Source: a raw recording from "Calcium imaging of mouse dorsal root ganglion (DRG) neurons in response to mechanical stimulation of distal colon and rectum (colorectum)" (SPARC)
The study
The colorectum, spinal nerves and attached T12 to S1 DRGs are kept ex vivo in 32-34°C Krebs solution. The colorectum is stimulated mechanically (distension, mucosal shear), then chemically, while one whole DRG is imaged. The collection was made to characterise chemosensitivity of colorectal afferents and map where they lie in thoracolumbar and lumbosacral DRGs.

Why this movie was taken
One recording of many, not chosen for its content. L6 DRG of mouse 20200702 (female, 29.9 weeks, saline group). The stimulus, inferred from the file name, is probably graded distension (15 to 60 mmHg); onset times are not recorded. VGLUT2 sensory neurons express GCaMP6f (brighter when calcium rises); only a small share serve the colon. Widefield. Top: fluorescence as deposited, reduced in size. Bottom: same field, aligned, each spot's rise over its baseline relative to its surroundings (black none, white 4%), lightly smoothed in space and time; it hides field-wide changes, and focus shifts, movement or debris can light it up. Rings or crescents during shifts are probably dust. 175 frames, one in 12 of 2100, so brief events can be missed. No time stamps (complete recordings last about 30-35 s); scale unknown.

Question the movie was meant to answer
Do any neurons in this ganglion change calcium during the recording, and if so which, where and when?

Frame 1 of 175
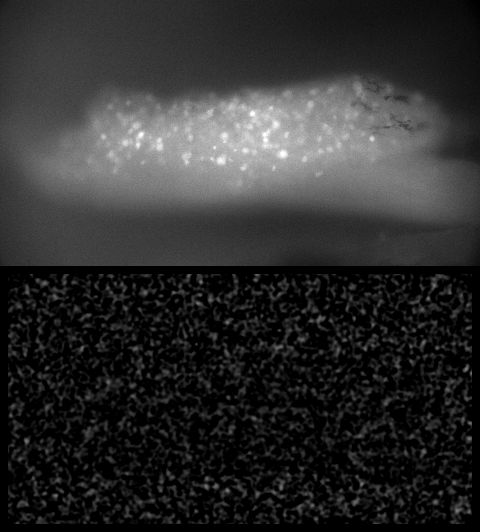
The L6 dorsal root ganglion houses the cell bodies of sensory neurons whose peripheral axons run through the spinal nerve, a small share of them to the colorectum, and whose central axons enter the cord. Stretch of the gut wall opens mechanically gated channels in the endings. If the resulting spikes invade the soma, voltage-gated calcium channels open and GCaMP6f brightens within tens of milliseconds, then fades over roughly a second as calcium is cleared. Probably graded distension is about to test which of these cells are stretch-sensitive colonic afferents.

For now the ganglion looks quiet. Dozens of somata stand out along its length, over a haze from deeper cells and axons, and the smoother, paler tissue beside and beyond them is probably nerve or root. Brighter somata need not be active: reporter level, resting calcium, cell size and depth all set baseline fluorescence. The change map supports rest, since its faint mottling is as strong outside the ganglion as within it and no soma-sized spot stands out, though a rise shared by all cells would be hidden. The dark branching cells at one end are probably pigment-bearing melanocytes in the covering, common in dark-coated mice, and may mask neurons beneath.

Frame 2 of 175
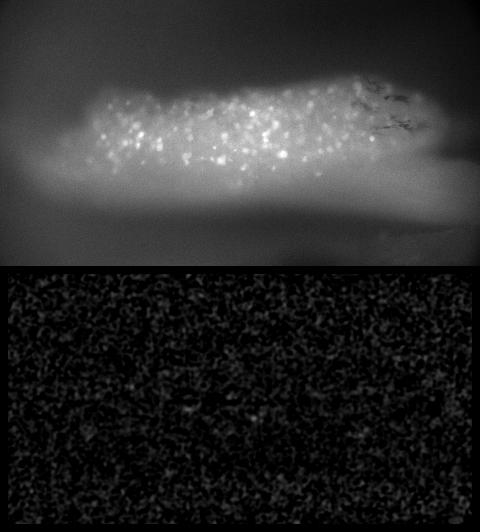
The ganglion is still essentially at rest, with no neuron showing a convincing calcium rise. The change map has a few faint, roughly soma-sized spots in the middle of the ganglion, the clearest among the bright central somata, at perhaps 1% over baseline. They stand only slightly above the mottling, and none of the somata beneath is visibly brighter in the fluorescence itself.

A single spike in a DRG soma can give a small GCaMP6f signal, so weak ongoing firing is possible. A slight shift of the tissue or of focus could equally produce such spots, because the edges of bright cells turn small movements into apparent changes. Only about 0.2 s separates the frames if the recording has the usual length. A real transient should therefore persist in the same soma, fading over the next few frames, whereas movement should light several cell edges together. No stretch response can be claimed yet.

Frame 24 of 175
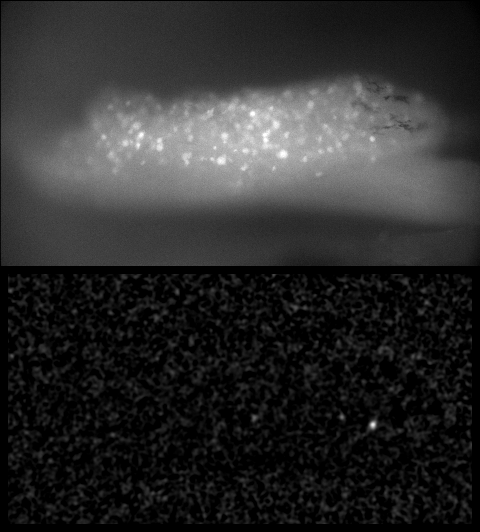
One small neuron, near the lower edge toward the pigmented end, fires in repeated bursts and is the first convincing active cell in this ganglion. Its calcium makes a brief first rise that peaks at frame 7 and is gone by 10. It rises again from frame 15 to about 2% at 18, dips slightly at 20 and reaches its highest level, over 3%, at 24. The soma brightens in the fluorescence itself, while the brighter soma just above it stays dark in the change map, which argues against movement or focus shift.

GCaMP6f signal from one spike should fade within about a second, so the second rise, lasting nearly two, probably means repeated spikes with calcium entering faster than it is cleared. Bursts that come and go in one cell alone suit spontaneous firing better than a shared stimulus, though a stretch-sensitive colonic afferent is not excluded.

A neighbour toward the middle rises with it from about frame 14. It matches the first cell at 18, then stays raised at a lower level through 24. The central spot from frame 2 hovers around 1%, slightly above the mottling, too weak to call.

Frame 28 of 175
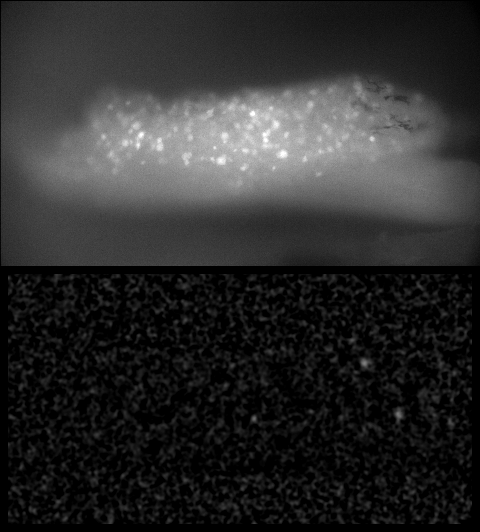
The first active neuron clears its calcium load just as two other neurons near the pigmented end switch on together. Its signal is still strong at frame 25, weaker at 26, faint at 27 and lost by 28, and the soma dims again in the fluorescence. A fall over roughly half a second is what GCaMP6f should show when spiking stops and calcium is pumped out and buffered. Its weaker neighbour fades more slowly and keeps a trace at 28.

The two new sites lie near the upper edge beside the melanocytes and just below them. Both begin to brighten at frames 25 to 26 and climb steeply through 28, the lower one by several percent in the fluorescence itself. Each is a soma-sized patch that only brightens, with no dark counterpart beside it, and resting somata across the ganglion do not change. That favours calcium entry over movement or a focus shift.

Near-simultaneous onset in two separate cells suggests a shared drive, such as a pressure step in the gut, with endings that respond at once. With a single onset, coincidence is still possible.

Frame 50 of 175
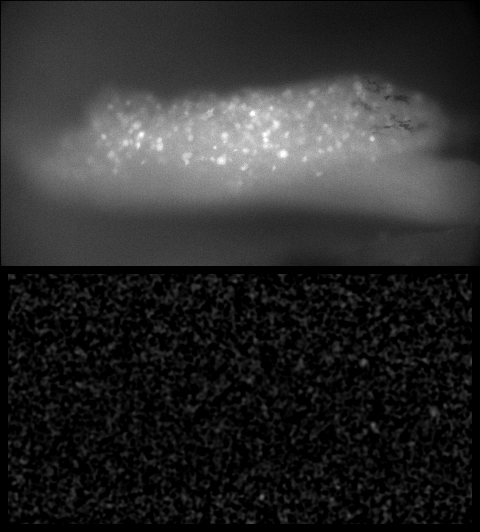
The two neurons near the pigmented end hold raised calcium together and then let it fall together, as slowly adapting afferents would during one held stretch. The upper-edge cell peaks around frames 30 to 41, then sags slowly. The cell below the melanocytes stays on a plateau to about 47. Both drop between 48 and 53, and a weaker cell beside the upper one, raised from about frame 30, falls with them. A brief burst would have cleared much sooner, so firing probably continued throughout, with some adaptation in the upper cell.

The episode lasts about 25 frames, or 4 to 5 s in a recording of the usual length. That is close to the 5 s pressure steps reported for this kind of preparation (PMC6513768), so a distension step is now a likely cause, though the stimulus itself is not recorded here.

The first active neuron fires again on its own schedule, with a small rise at 40 and a stronger one from 44 to 49. A soma in the middle of the ganglion gives a short transient around frames 39 to 42. Most other neurons stay quiet.

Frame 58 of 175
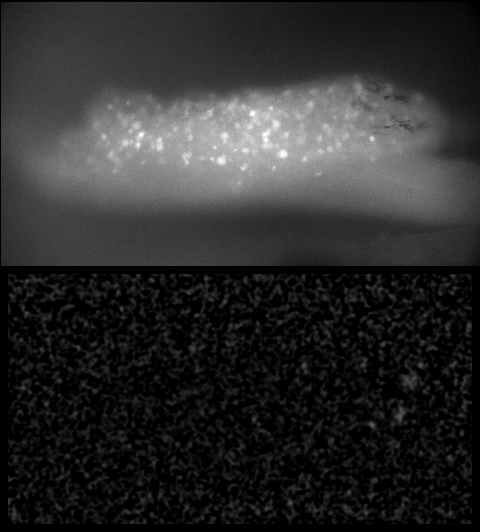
The neurons near the pigmented end fall silent together and then switch on together, which points to a stimulus they share. The upper-edge cell is the last to fade, and from frame 53 to 56 hardly any soma-sized signal remains. Even the first active neuron drops to one of its lowest levels, so firing has stopped or become too sparse for calcium to accumulate.

At frame 57 calcium rises again within a frame or two in the cell below the melanocytes, the two upper cells and the first active neuron. Two sites that were quiet during the earlier episode now join: a broad patch among the melanocytes and a small soma near the tip. The pause is only about 1 s, and this onset comes 32 frames, roughly 6 s, after the previous one.

A second pressure step fits best, and the recruits would then be afferents with a higher threshold, if pressure is rising from step to step. The whole ganglion shifts by a tiny fraction of a soma around this time, as a tug from the distending gut might cause, but correcting for that shift leaves the rises in place.

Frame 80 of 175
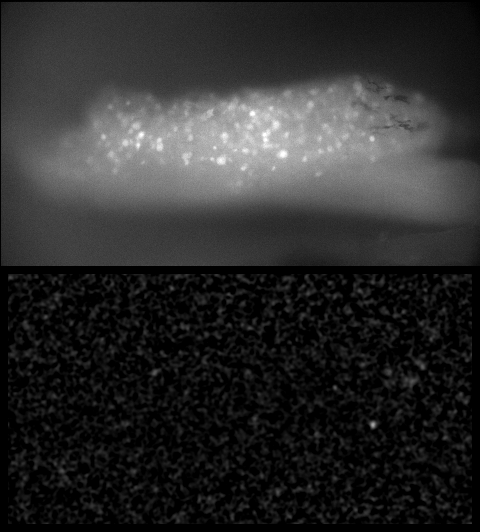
Five neurons or clusters near the pigmented end hold their calcium up through most of this stretch, as afferents would during a second held distension. The broad patch among the melanocytes and the cell just below them are strongest around frames 60 to 70. The tip soma and the two upper cells are raised with them at 1 to 1.5%. Most sag gradually after about 70 but persist to 80, which suggests sustained firing that partly adapts. These patches brighten in the fluorescence itself, in fixed places, while resting somata between them do not change, so slow tissue movement is an unlikely cause.

The first active neuron is also raised for much of this time, but in a pattern of its own. It dips at about 67, rises at 69, dips again at 76 and then climbs sharply by 80, its strongest signal since frame 24. It rarely returns fully to rest between peaks, so it probably keeps firing at a low rate with bursts on top. That rhythm suggests spontaneous discharge, perhaps with some added stretch drive. Most of the ganglion stays quiet.

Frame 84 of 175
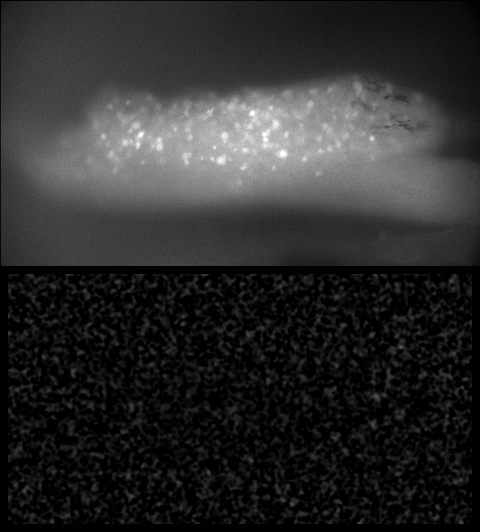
The neurons near the pigmented end switch off together again, about 25 frames after they came on. The broad patch among the melanocytes, the upper-edge cell and the tip soma still carry signal at frame 81 and fall by 83 to 84 to near the mottling. The smaller upper cell and the cell below the melanocytes keep a weak trace. Their onset was shared and their offset is shared, and this second episode is as long as the first. Release of a held gut pressure explains that better than independent discharge or local tissue movement.

The first active neuron ends a burst of its own over the same frames. Its signal peaks at 81, is about half that by 83 and is close to the mottling by 84, while its soma dims slightly in the fluorescence. The fall resembles its decline at frames 25 to 28, as expected when spikes become sparse and pumps and exchangers remove calcium. Its earlier decline came as the group switched on, whereas this one comes as the group switches off, so its firing is not simply tied to the shared drive.

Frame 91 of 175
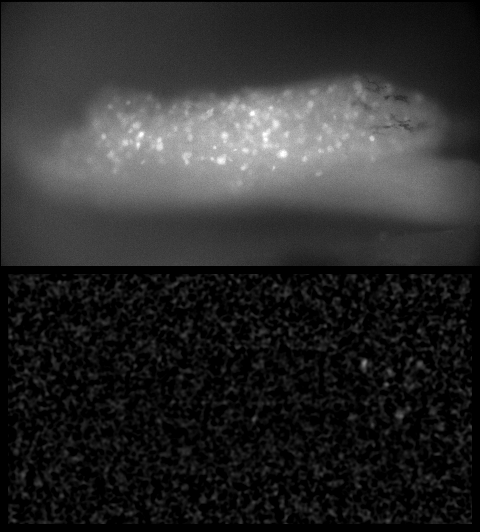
The neurons near the pigmented end respond for a third time, and the timing is now regular enough to suggest a timed stimulus. The upper-edge cell, its smaller neighbour, the tip soma and the cell below the melanocytes all rise at frames 89 to 91. The earlier onsets were at 25 and 57, so the interval is again 32 to 33 frames, with a silent gap of about a second before each restart. Graded distension delivered in equal steps would produce this pattern; random firing would not.

The upper-edge cell is the strongest by frame 91, while the broad patch among the melanocytes is still only weakly raised. Afferents whose endings lie in different parts or layers of the gut wall could respond at different speeds to the same pressure.

The first active neuron again goes its own way, with a small rise at 86 and 87 during the gap that is nearly gone by 89, probably a short burst of spontaneous firing. A small central spot is modestly raised from 89 to 91, as it has been on and off from the start. Most other neurons stay quiet.

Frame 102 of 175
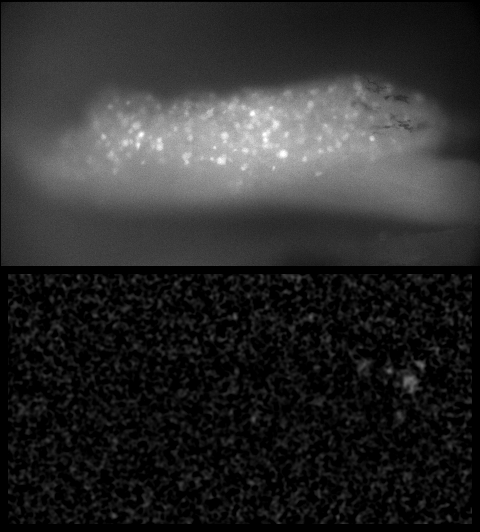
Stretch-responsive neurons near the pigmented end hold their calcium up through the third episode, and the broad site among the melanocytes becomes the strongest. It brightens sharply at frame 95, about a second after the others, is near its peak from 98 to 100 and remains clear at 102. Calcium entry there keeps pace with clearance, as in a neuron firing repeatedly. Its breadth, several times that of the first active cell, suggests light scattered from a deep soma or from several close together.

The tip soma climbs steadily and the smaller upper cell holds. The upper-edge cell stays strong to frame 100 and is weaker by 102, while the cell below the melanocytes begins to fade. Such differences fit afferents that adapt at different rates to the same pressure. All these sites brighten in the fluorescence itself after tissue shift is corrected, so movement beside pigment is not needed to explain them.

The first active neuron is weakly raised from about 91 to 97 and then silent from 99 although the others continue, which again separates it from the shared drive. The central spot is modestly raised at 97 to 102.

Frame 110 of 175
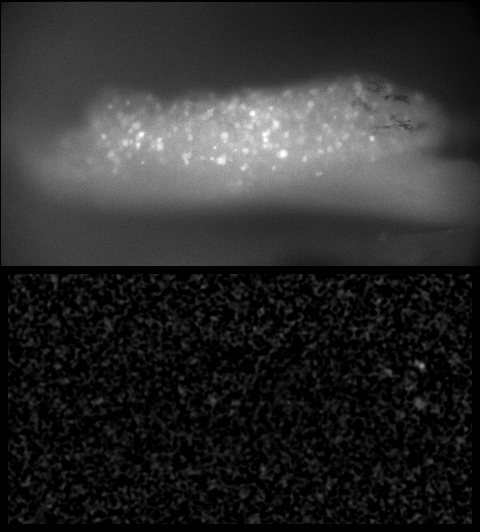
Neurons of the responding group part company late in the third episode, some adapting while others keep loading calcium. The broad site among the melanocytes stays high to frame 106, then falls and is barely above the mottling by 110. The upper-edge cell is almost lost by 106 to 108. Their firing has probably slowed enough for calcium clearance to win.

The tip soma does the opposite. It has climbed since about frame 90 and is strongest at 109 and 110, in a small, visible soma. If pressure is constant within the step, that slow climb means calcium entry still exceeds clearance there. The smaller upper cell stays raised too.

Below the melanocytes two neighbouring sources overlap. The earlier cell brightens again at 105 and 106, joined by an angled streak toward the tip, and from 107 a second compact spot emerges at the far end of that streak. Two adjacent neurons active in turn would look like this, and the ganglion barely moves over these frames.

The first active neuron fires another brief burst, peaking at frame 106 and gone by 109.

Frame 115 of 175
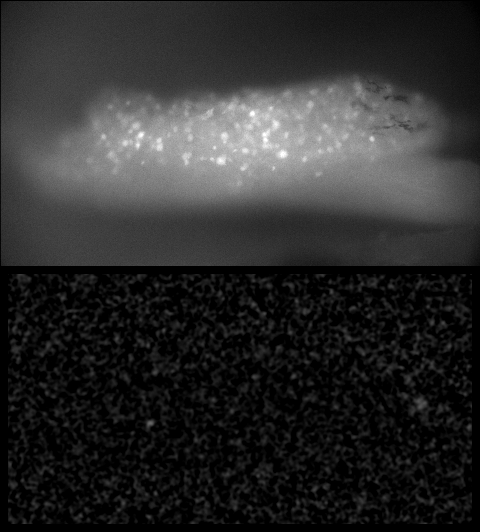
The third episode ends near the pigmented end just as a new neuron switches on at the opposite end of the ganglion. The tip soma weakens from frame 112 and is nearly lost by 115, and the cell below the melanocytes falls with it, about 25 frames after they rose. As at the ends of the earlier episodes, a fall over about half a second to a second is what GCaMP6f should show when spiking stops and calcium is cleared.

The second site below the melanocytes does not follow them. It has been raised since about 107 and stays so through 115, which suggests continuing firing in a neighbouring cell. At 112 the signal forms an angled streak, probably because both neighbours are still bright, and it becomes compact again once the first has faded.

Far from the pigment, near the lower edge, a soma-sized spot is faint at frame 113 and clear at 114 and 115. Its isolation and compact shape argue for a real neuron. Since it starts as the others stop, the rise of pressure that drove them is not its trigger; release of the gut wall, delayed recruitment or spontaneous firing are all possible.

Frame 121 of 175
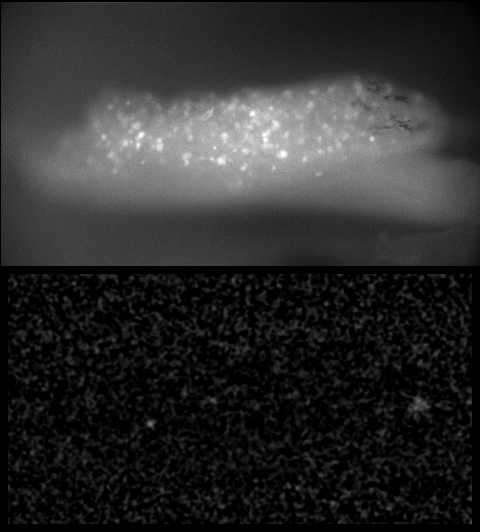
Two neurons stay active through a pause in which the stretch-responsive group is silent, so they are not simply following the shared drive. The small soma far from the pigment, near the lower edge, stays compact and in place through frame 121, more than a second after it appeared, and brightens slightly. That outlasts a single-spike GCaMP6f transient, so it is probably firing repeatedly, with calcium entry at or just above clearance. The soma brightens by 2 to 3% in the fluorescence itself, which makes it a convincing active neuron.

The second site just below the melanocytes also stays raised, now for over two seconds, and broadens a little, as a deep neuron firing steadily would.

Meanwhile the upper cells, the broad patch among the melanocytes and the earlier cell below them are at rest from about 117 to 120, and the tip soma is low. This is the same short gap seen after each earlier episode. The first active neuron is also quiet, with its soma at its dimmest of the recording so far. A weak spot nearer the middle flickers at 116 to 117 and 120 to 121, too faint to call.

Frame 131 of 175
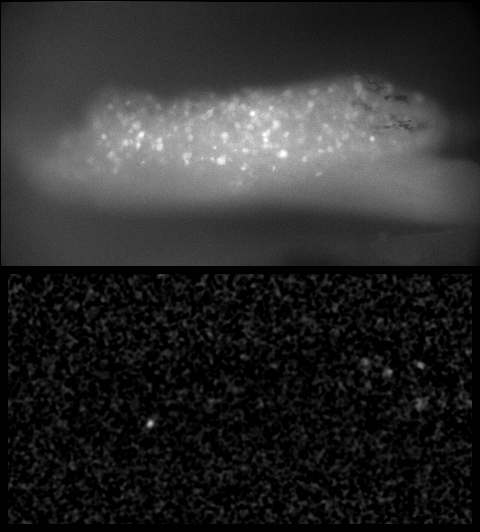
The stretch-responsive neurons switch on for a fourth time, and activity is now the widest so far. The upper-edge cell and the cell below the melanocytes rise at frames 121 to 123, the smaller upper cell at 125 and the tip soma climbs from about 127. This onset comes 32 frames after the third, the same spacing as before, and four equal episodes match the four pressures usually used in graded distension (15, 30, 45 and 60 mmHg, PMC6513768). Pressure is not recorded here, so that match is an inference.

The cell below the melanocytes responds only briefly this time and is weak by 127, while its neighbour toward the tip strengthens to a peak near 129. The tip soma is clear by 131.

The small soma far from the pigment, already firing in the gap, climbs further and is clearly stronger by 131. Its spikes now outpace clearance, perhaps because the new step adds to its drive. At 131 a compact spot also begins to show on the central side of the melanocytes. The first active neuron is almost silent, with one small rise at about 125 that barely clears its resting level.

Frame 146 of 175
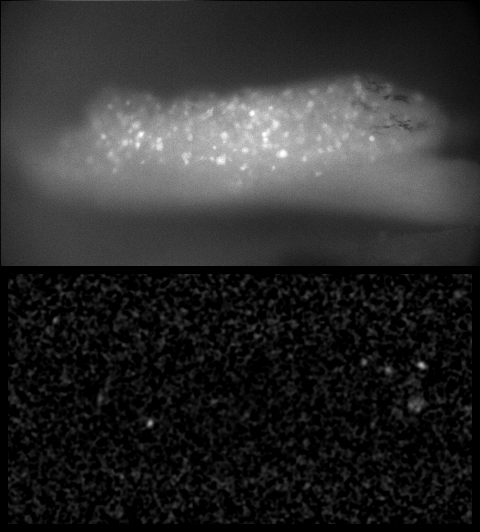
Most of the responding neurons keep firing through the fourth episode, each with its own pattern. The small soma far from the pigment has now been raised for over five seconds. Its signal remains compact, dips around frame 141 and peaks at 143 and 144, then eases by 146. Entry therefore fluctuates around clearance rather than climbing without limit.

A neuron on the central side of the melanocytes gives the clearest single burst of this stretch. It rises from frame 131, peaks at about 3% at 135 and is lost by 142, without having responded in any earlier episode. A cell with a high threshold, or one that fires only briefly to strong stretch, would behave this way. The tip soma is strong at 136, nearly silent at 139 and at its strongest at 145 to 146, so its firing comes in at least two bursts. The two upper cells dip around 140 and recover by 146, the smaller one to its highest level.

Below the melanocytes the signal splits at 136 and extends along the pigment at 138 to 139. The ganglion hardly moves then, so brief firing in a neighbouring cell is the likelier cause.

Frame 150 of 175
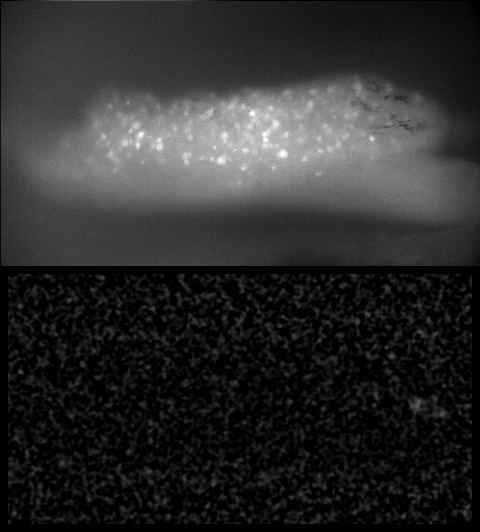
The fourth episode ends, and neurons at both ends of the ganglion lose calcium within about a second and a half of one another. The distant soma starts to fall first, after frame 144, is at half its peak by 147 and is nearly lost by 150. The tip soma is still strong at 146 and falls over about half a second. The upper-edge cell drops from 147 and is gone by 150, while its smaller neighbour falls to about half and then lingers. These declines match earlier ones, as expected when spiking stops and GCaMP6f follows calcium extrusion.

For the cells near the pigment this is the fourth shared offset, again about 25 frames after onset, so release of gut pressure is the best explanation. For the distant soma the evidence is weaker, because it began before this episode and started to fall slightly ahead of the others. A focus change is unlikely, since resting somata throughout the ganglion keep their contrast.

The broad site below the melanocytes outlasts the rest, stays high to 149 and weakens only at 150. Having also fired through the preceding gap, it behaves as a more tonic neuron.

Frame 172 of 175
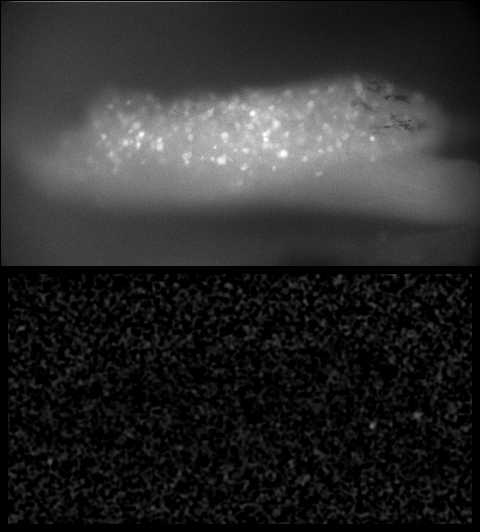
The stretch-responsive neurons stay quiet for about four seconds after the fourth episode, and no fifth response comes at the interval that separated the earlier ones. The upper-edge cell, tip soma and distant soma settle to rest, with the smaller upper cell fading more slowly, to about frame 157. That is expected if the series of pressure steps is over.

The first active neuron takes up its own rhythm again. It fires clear, compact bursts at about frame 153 and 159, the second the stronger, perhaps a small one near 165, and another at 172, while the brighter soma above it stays dark in the change map. Bursts roughly 6 to 8 frames apart, with the rest of the group silent, are good evidence of spontaneous discharge.

Below the melanocytes the broad signal declines after frame 162. A smaller spot about a soma's width away emerges at around 156 and rises slowly and steadily through 172. It could be a separate neuron firing at a low rate. A slow drift of the tissue over the same frames, with a slight loss of sharpness at this end, could also produce such a ramp.

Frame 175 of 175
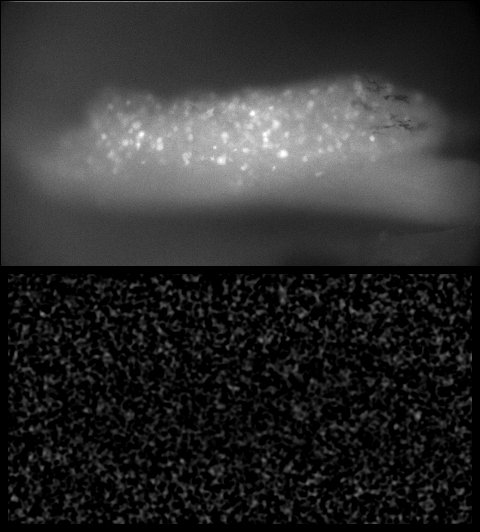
The first active neuron completes one more brief burst as the recording ends. Its compact signal peaks at frame 173, weakens at 174 and is nearly lost by 175, while the brighter soma above it stays dark in the change map. A fall within about half a second fits a single spike or short burst followed by calcium clearance. The mottling is stronger at 175, probably because smoothing has fewer frames to average at the end, so a faint remnant could be hidden.

The smaller site below the melanocytes stays in place and is at its brightest at 175, still rising slowly. Its steadiness while the other cell rises and falls shows a separate source, either a slowly firing neuron or an effect of gradual drift.

So a small set of neurons does change calcium, nearly all of them at the pigmented end. Several switched on and off together in four equal, evenly spaced episodes, which is what stepped distension should produce. The first neuron's repeated solitary bursts, before, between and after those episodes, suit spontaneous discharge instead.

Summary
The ganglion's sensory neurons carry signals from peripheral endings to the spinal cord. Spikes that reach the soma open calcium channels, and GCaMP6f brightens until calcium is cleared. One frame is about 0.2 s if the recording lasts 30-35 s.

Most of the ganglion stayed quiet. A group of neurons near the pigmented end switched on and off together four times: about frames 25-51, 57-82, 90-115 and 122-148. Each episode lasts about 25 frames (4-5 s), and onsets are 32-33 frames apart. This matches the four 5 s pressure steps (15, 30, 45, 60 mmHg) published for this kind of preparation (PMC6513768), so the group probably responds to gut distension.

Other cells differ. A small neuron near the lower edge, toward the pigmented end, fired irregularly from the start (peaks near frames 7, 18, 24, 48, 81, 106, 153, 159 and 173). A soma at the opposite end was raised from frame 113 to 149, starting as the third episode ended.

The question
Yes, some neurons change calcium, by up to a few percent. The upper-edge cell and its smaller neighbour respond in all four episodes, as does the cell below the melanocytes, though only briefly in the fourth. The tip soma joins in the second, third and fourth; the broad patch among the melanocytes mainly in the second and third. A cell on the central side of the melanocytes responds only in the fourth (131-141). These sites brighten in fixed places while some 120 resting somata change by only about 0.2%, and the rises remain after tissue shift is corrected. Another distension recording of this ganglion shows episodes at the same times, and one from another mouse shows the same spacing; a recording with mucosal shear does not.

The first neuron and the distant soma are real but not clearly tied to the episodes. The second site below the melanocytes (about 107-162) fired through a gap. The central spot, about 1% until frame 103, and the late slow rise below the pigment (156-175) may be drift. Pressure was not recorded, brief events fall between sampled frames, and a rise shared by all cells would be hidden.

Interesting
1. Different cells join at different episodes. If pressure rose from 15 mmHg, cells responding from the first would be low-threshold and those joining at the second high-threshold, classes described for L6 colorectal afferents (PMC6513768). Confident of the timing, moderately sure of the classes. Test: log the pressure, reverse the step order and add mucosal shear.

2. The first neuron bursts before, between and after the episodes and is almost silent in much of the fourth. Probably spontaneous discharge, perhaps modulated by stretch. Fairly sure of the pattern, unsure of the cause. Test: record longer at full frame rate with no stimulus, then with the distal nerve cut.

3. The responders cluster at one end. In other work, high-threshold muscular afferents gather in the caudal part of L6 while other classes do not (PMC6513768). Which end is caudal is not stated here, and pigment may hide further cells. Low confidence. Test: mark orientation and label colonic neurons by retrograde tracing.

